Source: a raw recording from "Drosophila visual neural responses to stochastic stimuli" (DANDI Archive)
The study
The authors altered ion channel expression in single neuron types of the fly's motion-detection circuit, to ask how the timing of excitatory and inhibitory inputs relates to the speed tuning of direction-selective T4 (light-edge) and T5 (dark-edge) cells. Mi1, a medulla neuron, is one of the excitatory inputs to T4.

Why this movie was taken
It is one of many recordings of neuron responses to visual stimuli in control and manipulated flies, not chosen for what it shows. A living female Drosophila with RNAi against the glutamate-gated chloride channel (GluCl) in Mi1 is imaged in the optic lobe by two-photon microscopy (930 nm). Mi1 expresses GCaMP6f, brighter when calcium rises. Single fluorescence panel, grey scale; fixed contrast, gamma 0.9, 1 px smoothing, enlarged 2x. The clip is 59.69 s (195 frames) from raw frames 4345-5124 of 11576; four raw frames are averaged per frame, about 0.31 s, so faster changes are blurred. Times assume 13 Hz; the series header says 3 Hz, taken as an error. Stored frames appear already motion-corrected, so black margins and jumps are possible; bleaching is uncorrected. Horizontal stripes or uniform flicker are probably stray stimulus light. The stimulus during the clip is not stored; spatial scale is unknown; orientation may be rotated or mirrored.

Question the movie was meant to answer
Does Mi1 calcium fluorescence change over time during the visual stimulus session in this GluCl-RNAi fly, and if so where and with what time course?

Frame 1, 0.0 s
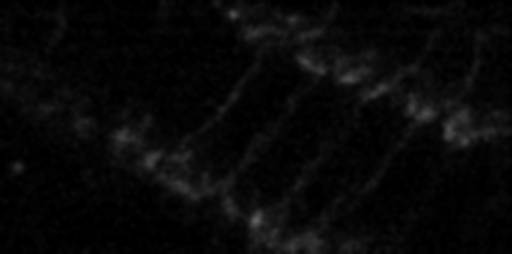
Mi1 is a columnar neuron, repeated once per visual column, and here several neighbours are cut lengthwise as they cross the medulla. Thin neurites run roughly parallel between two bands of brighter, knotted arbors. Because some neurites continue past the upper band, it is probably the mid-medulla arbor (layer M5), and the opposite band probably the terminals in M9/10, where Mi1 contacts T4 dendrites. The unknown orientation leaves this tentative.

From other work, light hyperpolarizes the lamina neuron L1 and reduces its glutamate release. Glutamate can inhibit Mi1 by opening GluCl, so brightening relieves that inhibition, Mi1 depolarizes, calcium enters, and its terminals release acetylcholine onto T4. RNAi against GluCl might be expected to weaken this sign-inverting step. In other work, however, GluCl knockdown in Mi1 alone left its ON calcium responses to flashes no different from controls, so parallel pathways, including GABAergic ones, can carry the response (PMC6845231). The recording tests whether calcium still fluctuates, and in which compartment.

At this moment the Mi1 cells show low GCaMP6f signal: neurites are barely visible and arbors modestly brighter, with a few bright varicosities, one in the presumed terminal band. Arbors pack more membrane and cytoplasm than neurites, and expression varies between cells, so a single frame cannot show which spots are active. This serves as a reference, not necessarily a resting state, since the stimulus is unknown.

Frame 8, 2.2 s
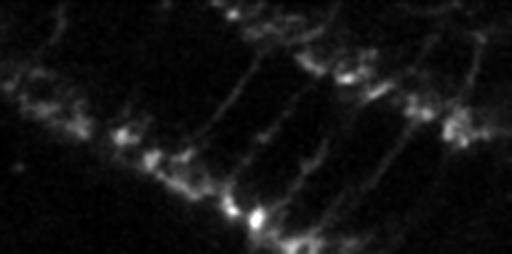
The Mi1 cells go through a shared calcium rise, so these GluCl-knockdown neurons can still be strongly excited. GCaMP6f first dips slightly, then stays low in most columns until about 1.5 s, while one mid-medulla arbor brightens nearly alone from about 0.6 s. Between 1.5 and 2.2 s both bands brighten across many columns, roughly two- to fourfold in each. That early arbor, already raised, gains only about a quarter more, so the columns are not simply scaling together.

A flash or brightening spanning many columns probably depolarized the cells together and opened voltage-gated calcium channels, which would favour transmitter release onto T4. Residual GluCl or other inputs could carry this drive; without stimulus timing or a control, neither can be assigned. Stray light is a poor explanation, because the gaps between neurites stay dark and an isolated spot beyond the terminals does not brighten with the cells. The newly distinct segment of one neurite may partly reflect a small focus shift.

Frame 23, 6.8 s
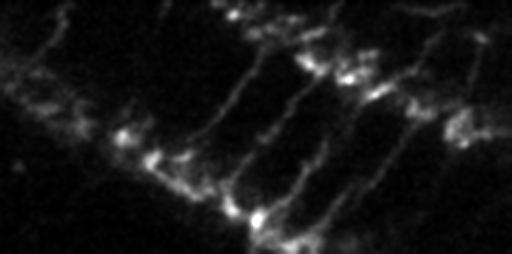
The Mi1 columns now diverge, pointing to spatially local input. The shared activity eases by about 3.7-4.3 s, most clearly in some presumed mid-medulla arbors, though terminals keep most of their signal. The whole field then brightens at 4.9-5.2 s, drops back at 5.5-5.8 s, and the central columns brighten again to a peak at 6.8 s. Their mid-medulla arbors, connecting neurites and several terminals rise together, so calcium probably rises through much of each cell. By 6.8 s, terminals at both ends of the row have fallen well below their 6.2 s level, and the arbors at the end of the mid-medulla row have dimmed too.

Because Mi1 is retinotopic, a bright patch or pattern over the central columns could explain this, with flanking columns seeing darkening or receiving surround inhibition; both are guesses. The earlier whole-field flash explanation need not apply here. The tissue layout hardly changes from 2.5 to 6.8 s, so the opposite changes in centre and flanks are unlikely to come from focus or stray light. These GluCl-knockdown cells therefore retain second-scale, column-specific fluctuations, though whether they are weakened cannot be judged without controls.

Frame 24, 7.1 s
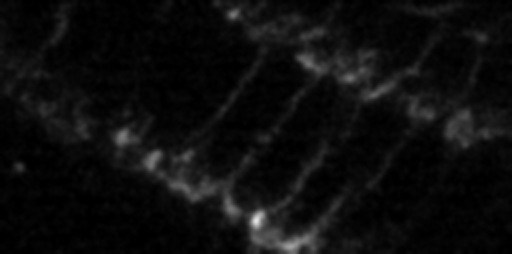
The Mi1 cells abruptly lose GCaMP6f signal, ending the central-column rise within one frame interval (about 0.3 s). Signal roughly halves in both bands: the central mid-medulla arbors fall most, to about two-fifths, and the arbors at the end of the row and most presumed terminals drop to about half. The brightest terminal varicosity and its neighbours toward that side keep somewhat more.

Probably the excitatory drive stopped, or inhibition arrived, closing voltage-gated calcium channels while pumps and buffers cleared calcium. Darkening would raise L1 glutamate release, but with GluCl knocked down, residual channel, GABAergic input or simple loss of excitation could each account for the fall. The drop is fast but plausible for GCaMP6f, which decays over a few hundred milliseconds.

The neurites and arbors keep the same layout across the step, so focus contributes little and the fall is good evidence of a real calcium decrease.

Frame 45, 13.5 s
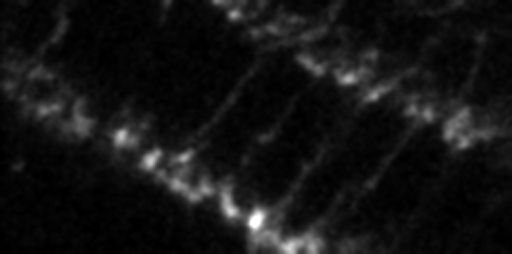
The Mi1 cells pass through about four seconds of low calcium, then share a second broad rise, so the synchronous excitation at 2.2 s was not a one-off. The terminals that still held signal at 7.1 s lose most of it by 8.0 s, and most columns stay dim until 11.4 s. Only brief, weak local activity remains: the mid-medulla arbor at the end of the row outlasts its neighbours at 8.0 s, several central arbors and terminals brighten for a single frame at 9.5 s, and the neighbour of the end arbor is slightly the brighter of the two by 10.5 s. Both bands then step up at 11.7-12.0 s, drop back at 12.3 s and climb again from 12.6 s to a strong level at 13.5 s, across the row.

Renewed depolarization probably opens voltage-gated calcium channels near release sites, because terminals exceed their 7.1 s level. Two steps suggest that drive arrived, lapsed and returned. A focus shift could add some contrast, but a staged rise across columns is hard to explain by focus alone, and the isolated spot does not track it, arguing against stray light. The varied arbor activity might reflect a moving or randomly changing pattern. GluCl knockdown clearly leaves Mi1 drivable, by residual GluCl or other inputs.

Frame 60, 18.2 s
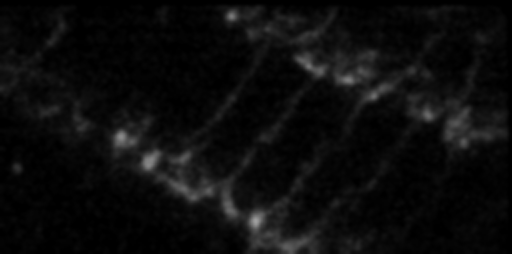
The Mi1 columns sustain the broad calcium rise for about three more seconds, then lose it in two stages, flanks before centre. After a dip at 13.8-14.2 s, both bands recover by 15.1-15.7 s. At 16.6 s the central presumed terminals brighten again, while terminals at both ends of the row and the end mid-medulla arbor hold or already dim. By 17.2 s the far-end terminals have almost vanished and most compartments have fallen. The central terminals then rebound at 17.5 s, one of them about doubling, with a connecting neurite, before fading by 18.2 s; the central mid-medulla arbors keep much of their signal.

This suggests excitation was withdrawn or inhibition arrived across the field, with a last pulse of drive limited to central columns, and clearance then lowering calcium. Because GluCl was knocked down, the decline need not be glutamate-driven.

Focus confounds single frames: one neurite breaks up at 13.5 and 16.6 s but is continuous at 18.2 s. Terminals stay bright at 15.1-16.0 s with that neurite continuous, and the 17.5 s rebound spares the far end, so focus alone does not explain the sequence.

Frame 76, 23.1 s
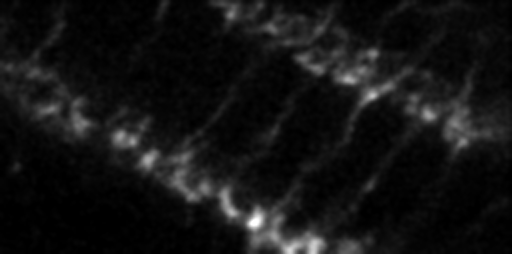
The Mi1 cells briefly reactivate, fall to a low point, then enter a third broad calcium rise in which the mid-medulla arbors lead slightly. Everything dims at 18.5 s; at 19.1 s the central mid-medulla arbors nearly triple while terminals gain less, about 1.4- to 2.4-fold, so the flare is weighted toward the arbors rather than confined to them. Both bands then dim to a minimum near 20.9 s. The central arbors are back at full level by 21.5 s, whereas terminals make most of their gain between 21.2 and 22.2 s, the far end last.

From other work, L1 glutamate reaches Mi1 in M5 as well as in M1 (PMC6845231), so an early M5 signal could reflect local input there, with depolarization spreading to calcium channels in the terminals. The lag, roughly 0.3-0.5 s, is still too long for electrical spread alone, so threshold effects, local inhibition or different columns being driven may contribute.

Between 22.5 and 22.8 s the neurite layout shifts abruptly, so focus may colour the signal at 23.1 s. The terminals had completed most of their rise by 22.2 s with the layout little changed, supporting a real calcium rise in these GluCl-knockdown cells.

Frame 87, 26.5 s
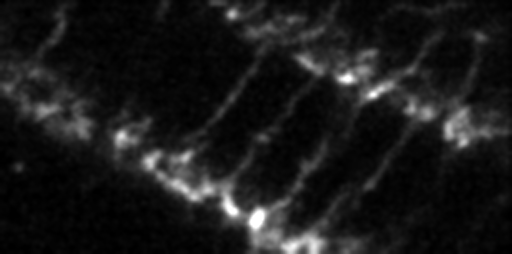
The Mi1 cells hold their third broad calcium rise for nearly three seconds, then the central columns climb further within about 0.6 s. From 23.1 to 25.8 s both bands fluctuate, dipping near 24.0 s, peaking briefly at 25.2 s and dipping again at 25.5 s, while the raised level persists. Because it outlasts changes in which neurites are in view, the 23.1 s rise was probably mostly real calcium.

At 26.2-26.5 s the central presumed terminals brighten sharply along with the central mid-medulla arbors and several connecting neurites, while the far-end terminals change little. Sustained depolarization probably keeps some calcium channels open during the plateau; extra local drive to the central columns could then raise calcium throughout those cells.

A focus shift is a serious rival for this last step, because the layout changes between 25.8 and 26.5 s: one neurite breaks up near its arbor and a varicosity sharpens on another. However, the central columns made a similar late jump at 6.8 s with the layout steady. The plateau remains the firmer evidence of sustained activity in these GluCl-knockdown cells.

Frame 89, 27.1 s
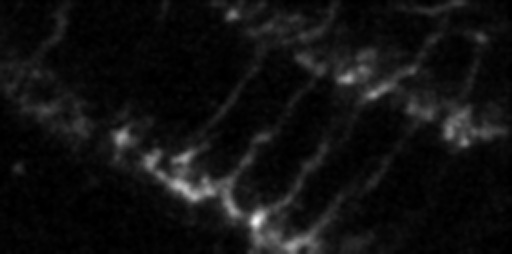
The Mi1 cells end their third broad calcium rise within about 0.6 s, and the columns again let go in sequence, flanks before centre. By 26.8 s the terminals at both ends of the visible row have already dimmed, along with part of the mid-medulla band, while the central presumed terminals keep most of their signal. By 27.1 s those central terminals fall too, and the mid-medulla arbors dim further. The far-end terminals also led the fall at 17.2 s, so the flanking columns may lose drive earlier or clear calcium faster; because both ends lead, a single edge sweeping along the row fits poorly.

Probably excitation stopped or inhibition arrived, calcium channels closed, and pumps and buffers cleared the calcium, which would reduce acetylcholine release onto T4. With GluCl knocked down, withdrawn excitation or GABAergic inhibition could suffice, as could residual GluCl.

Several neurites remain traceable, and one becomes more distinct near its terminal as that terminal dims. Loss of the whole imaging plane is therefore unlikely, though a small focus shift may alter individual spots.

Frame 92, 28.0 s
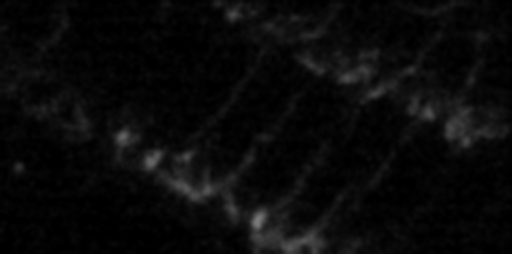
The Mi1 cells finish unloading calcium from the third broad rise, and this time terminals, neurites and arbors fall together. The central presumed terminals drop at each step from 27.1 to 28.0 s, and the connecting neurites fade with them. The mid-medulla arbor at the end of the row declines over the same second, with only a brief slowing at 27.4 s. The far-end terminals, already low, fall to about half of what remained.

A graded decline over about a second suits closed calcium channels, with pumps and buffers clearing calcium and GCaMP6f adding its own decay of a few hundred milliseconds. Excitation was probably withdrawn across most columns.

The neurites keep nearly the same layout and the isolated spot shows no clear dimming, so this fall, like the one at 7.1 s, is good evidence of a real calcium decrease. It does not show whether glutamate contributed in these GluCl-knockdown cells.

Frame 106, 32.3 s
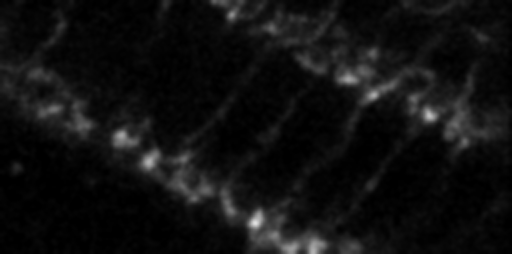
The Mi1 cells separate their compartments here: two neighbouring central mid-medulla arbors flare while the presumed terminals stay low, then a fourth broad rise fills the terminals. Those arbors brighten sharply by 28.6 s, dip at 30.2 s, flare again at 30.8 s and fade by 31.7 s. Their neurites brighten only modestly, and most terminals dim until 30.2 s. Terminals recover from 31.7 s and brighten across the row by 32.3 s, far end included, as the central arbors stay below their peak.

Local input, perhaps from L1 or others in M5, may open calcium channels near the arbor without depolarizing the terminals enough, or local inhibition may hold the terminals down. Broader drive probably follows.

Neurites shift at 32.3 s, so focus may inflate the last step, but terminals were already rising at 31.7 s and the isolated spot does not brighten. Broad rises now recur roughly every 9-11 s, which hints at, but does not prove, a repeating stimulus.

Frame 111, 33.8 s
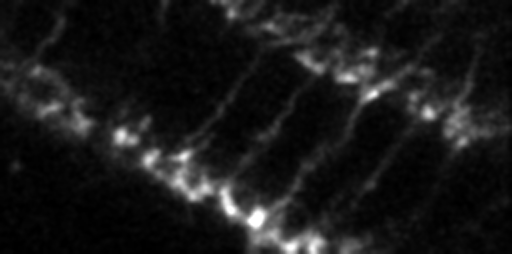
The Mi1 cells deepen the fourth broad calcium rise, and the later part of the gain is concentrated in the central columns, so a shared rise again becomes local. The central presumed terminals brighten in steps, climbing by 32.9 s, pausing or easing slightly at 33.2-33.5 s, then reaching their highest level here at 33.8 s, about twice their 32.3 s level. Several connecting neurites strengthen with them, while the central mid-medulla arbors gain less. The far-end terminals gain roughly two-fifths by 32.9 s and then stop climbing, dimming a little at 33.5 s.

GCaMP6f normally rises faster than this, so the slow climb probably reflects sustained or repeated depolarization, with calcium entering the terminals faster than pumps remove it. More local excitation, or less inhibition, could favour the central columns; these GluCl-knockdown cells cannot reveal which.

Focus contributes, because neurite segments near the mid-medulla band change and one becomes continuous to its terminal. However, the central terminals keep their layout as they brighten, so a real calcium rise remains likely.

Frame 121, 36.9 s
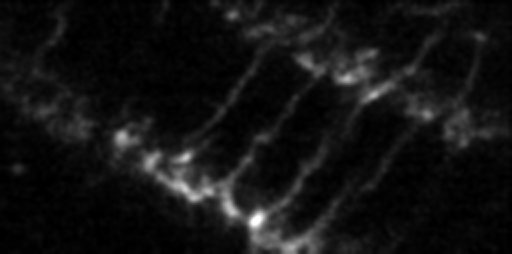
The Mi1 cells keep the fourth calcium rise going for nearly three seconds, surge once more in the central columns, then begin to let go, flanking columns first. The central presumed terminals dip at 34.5 s, recover strongly at 34.8-35.4 s and ease by 36.0 s, then jump at 36.6 s together with their mid-medulla arbors and neurites, while the far-end terminals already slip. At 36.9 s terminals at both ends and the mid-medulla arbor at the end of the row dim sharply, while central columns keep more signal. Renewed depolarization probably sustains calcium entry until drive is withdrawn or inhibition arrives.

The onsets of these declines, near 6.9, 16.9, 26.8 and now 36.9 s, are spaced 10 s apart. This supports a repeating stimulus better than the rises did, though an internal rhythm remains possible in these GluCl-knockdown cells. A central jump also preceded the falls at 6.8, 16.6 and 26.5 s.

The layout shifts between 36.3 and 36.9 s, so a recurring tissue movement could mimic part of these changes. The fall at 7.1 s had the same flank-first order with the layout steady, which is better evidence that it reflects calcium.

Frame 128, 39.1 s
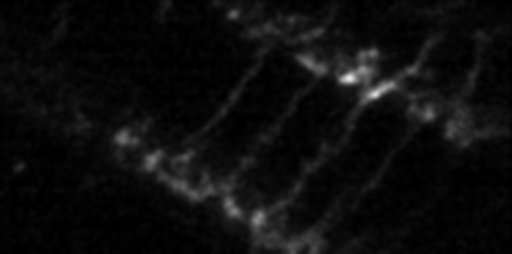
The Mi1 cells finish the fourth broad rise, then their compartments part again: two central mid-medulla arbors flare while the presumed terminals keep losing calcium. The central terminals recover briefly at 37.5 s, and both bands are dim by 38.2 s. The arbors brighten sharply at 38.5 s, stay high at 38.8 s and ease at 39.1 s. The terminals regain little at 38.5 s and then fade further, the far-end ones almost to background.

Drive to the terminals has probably ended, leaving pumps to clear calcium, while local input near the arbors opens calcium channels there. Weak spread along the neurite, or inhibition at the terminals, could keep them quiet.

Similar arbor flares followed the falls near 18 and 28 s, at 19.1 and 28.6 s, so this sequence also recurs about every 10 s. That strengthens the case for a repeating stimulus driving these GluCl-knockdown cells. Neurite clarity changes somewhat, but the isolated spot stays steady and the layout holds through the flare, so focus is a weaker explanation here.

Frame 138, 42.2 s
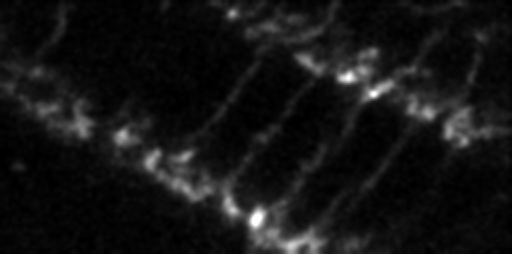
The Mi1 cells clear the calcium left by the arbor flare, then enter a fifth broad rise. The central mid-medulla arbors regain slightly at 40.0 s, and both bands reach a low at 40.6-41.2 s. Terminals and arbors, including those at the end of the mid-medulla row, then begin to brighten together by 41.5 s. The gain is steepest by 41.8 s and near complete in most compartments at 42.2 s, greatest in one central terminal varicosity, while the far-end terminals reach the same stage about one frame later.

Shared depolarization probably opens calcium channels in both compartments at nearly the same time, so the arbor lead seen in the third rise is not a fixed feature. The far-end columns, often first to fall, may get drive slightly later or more weakly; this is a guess.

The roughly 10 s spacing holds again, favouring a repeating stimulus that GluCl knockdown does not abolish. The tissue keeps nearly its earlier layout through 42.2 s, so focus is an unlikely source of this rise.

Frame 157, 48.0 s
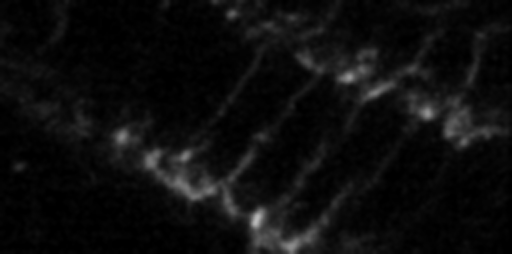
The Mi1 cells hold their fifth broad calcium rise for about four and a half seconds, surge in the central columns, then release it in the familiar order, flanking columns first. Terminals gain further by 43.1 s across the row, far end included, while the central mid-medulla arbors ease slightly; both bands then stay raised to 46.5 s. At 46.8 s central terminals, their neurites and arbors jump as the far end slips. By 47.1 s terminals at both ends of the row have dimmed, the far end by about half, and the mid-medulla arbors partly, yet some central terminals keep much of their signal. By 48.0 s those fall too, leaving the far end near background.

Sustained depolarization probably keeps terminal calcium channels open until excitation is withdrawn or inhibition arrives, after which pumps clear calcium. Because both ends lead the centre, the order may reflect a longer-lasting central drive or slower central clearance rather than an edge passing along the row.

The decline again comes about 10 s after the last, so these GluCl-knockdown cells keep following what is probably a repeating stimulus. A focus shift shapes the early gain, since one neurite breaks up at 43.1 s. From 46.8 to 48.0 s, however, the layout holds and the isolated spot does not clearly dim, supporting a real calcium fall.

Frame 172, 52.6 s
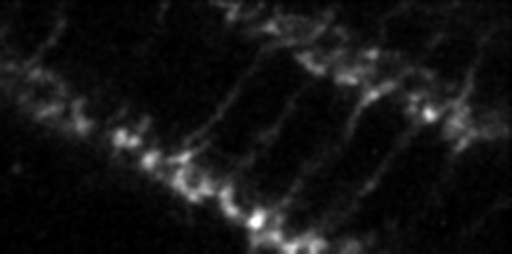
The Mi1 cells run down to their lowest calcium of this cycle, then enter a sixth broad rise, again about 10 s after the last. Some central mid-medulla arbors brighten only slightly at 48.6 s while terminals dim, so the arbor flare expected at this phase is weak at best. Terminals then decline to a low at 51.1 s, too gradually for GCaMP6f decay alone; waning drive or slow calcium clearance probably contributes. One mid-medulla arbor stays comparatively bright throughout.

By 51.7 s terminals brighten steeply, the arbors less so, and by 52.6 s the far-end terminals re-emerge. Shared depolarization probably opens calcium channels concentrated near release sites. The far end again fills late, fitting later or weaker drive there.

A focus shift likely inflates the 52.6 s gain, because far-end neurites appear as a central one fades. The 51.7 s rise precedes most of that change, and the isolated spot does not brighten, so these GluCl-knockdown cells probably keep following a repeating stimulus.

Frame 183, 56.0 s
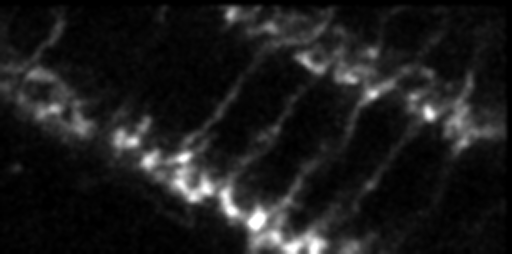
The Mi1 cells hold their sixth broad calcium rise for over three seconds, in pulses rather than a flat plateau. The central presumed terminals dip at 52.9 and 53.8 s around a partial recovery at 53.5 s, strengthen through 54.2-54.8 s, drop at 55.1-55.4 s, then rebound from 55.7 s to their brightest here at 56.0 s. Central mid-medulla arbors and connecting neurites also rebound, so calcium probably rises through much of each cell. The far-end terminals stay raised throughout, suggesting their 52.6 s reappearance was not only a focus effect.

Repeated depolarization probably reopens calcium channels before pumps finish clearing the previous load, as expected if several light changes fall within one stimulus cycle. Central columns also jumped near 6.8, 16.6, 26.5, 36.6 and 46.8 s, the same phase of the 10 s cycle. The other pulses within these rises do not line up from cycle to cycle, so in these GluCl-knockdown cells only the late central jump looks repeatable, while finer drive may be irregular.

Tissue movement complicates individual pulses, as a registration margin appears and far-end arbors sharpen. However, the final rebound occurs with a similar neurite layout and without brightening of the isolated spot, favouring real calcium entry.

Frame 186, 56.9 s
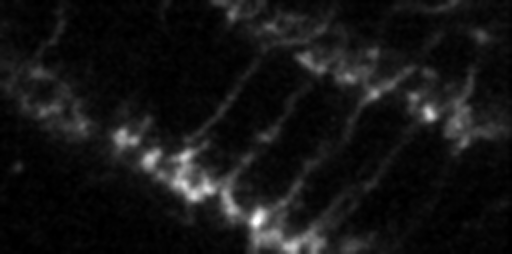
The Mi1 cells begin releasing their sixth broad calcium rise, about 10 s after the last decline, so the cycle has now ended on schedule six times. By 56.3 s presumed terminals at the far end and centre have already eased together. The central ones change little at 56.6 s, then fall again by 56.9 s. By then the far-end terminals have lost about half of their rise, while the central ones have lost a quarter to two-fifths, so the far end still leads, though by less than before. Mid-medulla arbors and neurites dim too, although one bright varicosity near the end of that row keeps more signal.

Probably excitation was withdrawn or inhibition arrived, so calcium channels closed while pumps cleared the load and GCaMP6f decayed. In these GluCl-knockdown cells, the fall alone cannot identify which.

New processes beyond the mid-medulla arbors show a slight focus shift, but the terminals keep their layout and the isolated spot does not clearly dim, supporting a real calcium decrease. The brightest terminals are clipped at their peak, which may hide their early loss.

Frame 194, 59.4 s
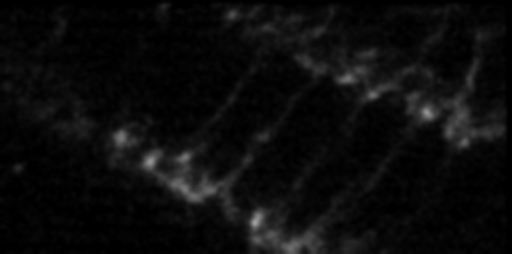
The Mi1 cells clear their sixth broad calcium rise in two steps, interrupted by another arbor flare. Both bands dim by 57.8 s, then the mid-medulla arbors and connecting neurites brighten at 58.2 s. The arbors stay high at 58.5 s, as most terminals gain little or keep declining, although one central varicosity briefly rebounds. By 59.4 s both bands are low and the far-end terminals are near background.

Local input near the arbors probably opens calcium channels there, with depolarization spreading only weakly to the terminals; inhibition at the terminals could do the same. The flare comes about 10 s after the weak one at 48.6 s, so that cycle's weakness probably reflects variable strength rather than loss of the response.

A registration margin shows that the tissue moved, but the final fall occurs with nearly the same layout and a persistent isolated spot. These GluCl-knockdown Mi1 cells thus show recurrent calcium changes, with broad rises lasting seconds and briefer arbor-weighted flares. A repeating stimulus is the likely cause; the effect of the knockdown itself needs controls.

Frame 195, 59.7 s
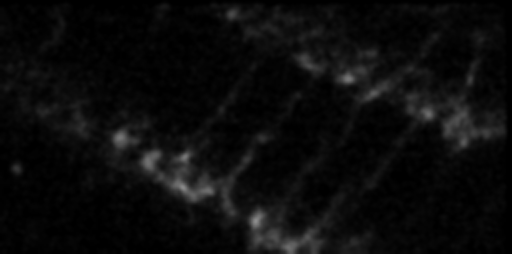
The Mi1 cells stay in the low-calcium trough after the sixth broad rise, with no clear new calcium event in this last interval. The presumed terminals keep nearly the same level, and the brightest varicosity near the end of the mid-medulla row dims slightly. That loss could be the tail of calcium clearance after the arbor flare. However, a neighbouring neurite becomes more continuous while others break up near their arbors and the isolated spot brightens a little, so a small focus shift explains much of the difference.

With little excitation, calcium channels are probably mostly closed, while pumps hold calcium low. The clip stops before the next broad rise, which the roughly 10 s spacing would place near 61-62 s, so that prediction goes untested. These GluCl-knockdown cells clearly change calcium over time, but linking the cycle to light, or its size to the knockdown, needs stimulus timing and control flies.

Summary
Mi1 neurons relay light information to T4 through columnar processes, seen here between presumed mid-medulla arbors (probably M5) and presumed terminals in M9/10. From other work, light lowers L1 glutamate release, relieving GluCl-mediated inhibition of Mi1; yet GluCl knockdown in Mi1 alone left its ON responses intact, so parallel pathways can carry them (PMC6845231). Here, these knockdown cells went through six broad GCaMP6f rises, starting near 1.7, 11.7, 21.5, 32, 41.5 and 51.5 s and breaking near 6.9, 16.9, 26.8, 36.9, 47 and 56.9 s. Calcium was thus raised for about 5 s and low for about 5 s of each 10 s cycle.

Depolarization probably opened calcium channels; its withdrawal, or inhibition, then let pumps clear the calcium. After several falls, mid-medulla arbors flared more than terminals (19.1, 28.6, 38.5 and 58.2 s; weakly at 48.6 s). Terminals at both ends of the row fell before central ones. The low level between rises crept up by roughly half in central terminals, but little at the far end. The clip ended in a low-calcium trough. Another GluCl-knockdown fly in the dataset shows the same 10 s alternation of roughly 5 s high and 5 s low, so a repeating stimulus is much likelier than an internal rhythm, though its light sequence is unknown. Focus shifts recurred with the later cycles and altered individual neurites, but the first rise and fall occurred with a steady layout.

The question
Yes: Mi1 calcium fluorescence changes over time. The movie answers this clearly, but its link to light only partly. Both bands cycle every 10.0 s (if 13 Hz is correct), about three- to fivefold in the presumed terminals and about twofold in the mid-medulla arbors; the brightest terminals are clipped, so their change is underestimated. The 32.3 s frame shows terminals raised across the row, far end included; at 0.0 and 59.7 s they are dimmer, and at 48.0 s the far end has faded while central terminals keep signal. Rises usually build over about 0.5-2 s and falls take from about 0.3 s to nearly 3 s, slowest in central columns. The 6.8-7.1 s and 27.1-28.0 s falls, with a stable layout, are the best evidence against focus alone. A control clip from another part of a session shows weaker, less regular rises, but its stimulus may differ, so it cannot show whether GluCl knockdown altered response size, speed or polarity.

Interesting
1. Arbors and terminals can separate: central mid-medulla arbors flare while most terminals change little (28.6, 38.5, 58.2 s). At 19.1 s terminals rose too, but less. Local M5 input, or inhibition at the terminals, could cause this. Confidence is moderate, as the pattern recurs but strength and focus vary. Simultaneous volumetric imaging of both layers with a calcium-independent marker, plus voltage imaging, would test it.

2. Far-end terminals fell before the central ones in all six cycles, by about 0.2-1.2 s, and terminals at the opposite end also led. Because both flanks lead, a single edge sweeping along the row fits poorly; longer central drive, surround effects or slower central clearance fit better. Confidence is moderate: the order appeared at 6.9 s without tissue movement. Far-end terminals filled late only in some cycles (clearest at 52 s). Mapping receptive fields would separate these.

3. Central columns jumped just before every fall, near 6.8, 16.6, 26.5, 36.6, 46.8 and 56.0 s, often as the flanks were already dimming. Other pulses within the rises did not repeat from cycle to cycle, as irregular drive would produce. Confidence is low to moderate, because focus shifted near 16.6, 26.5 and 36.6 s. Aligning unaveraged frames to the stimulus, in control and knockdown flies, would test it.

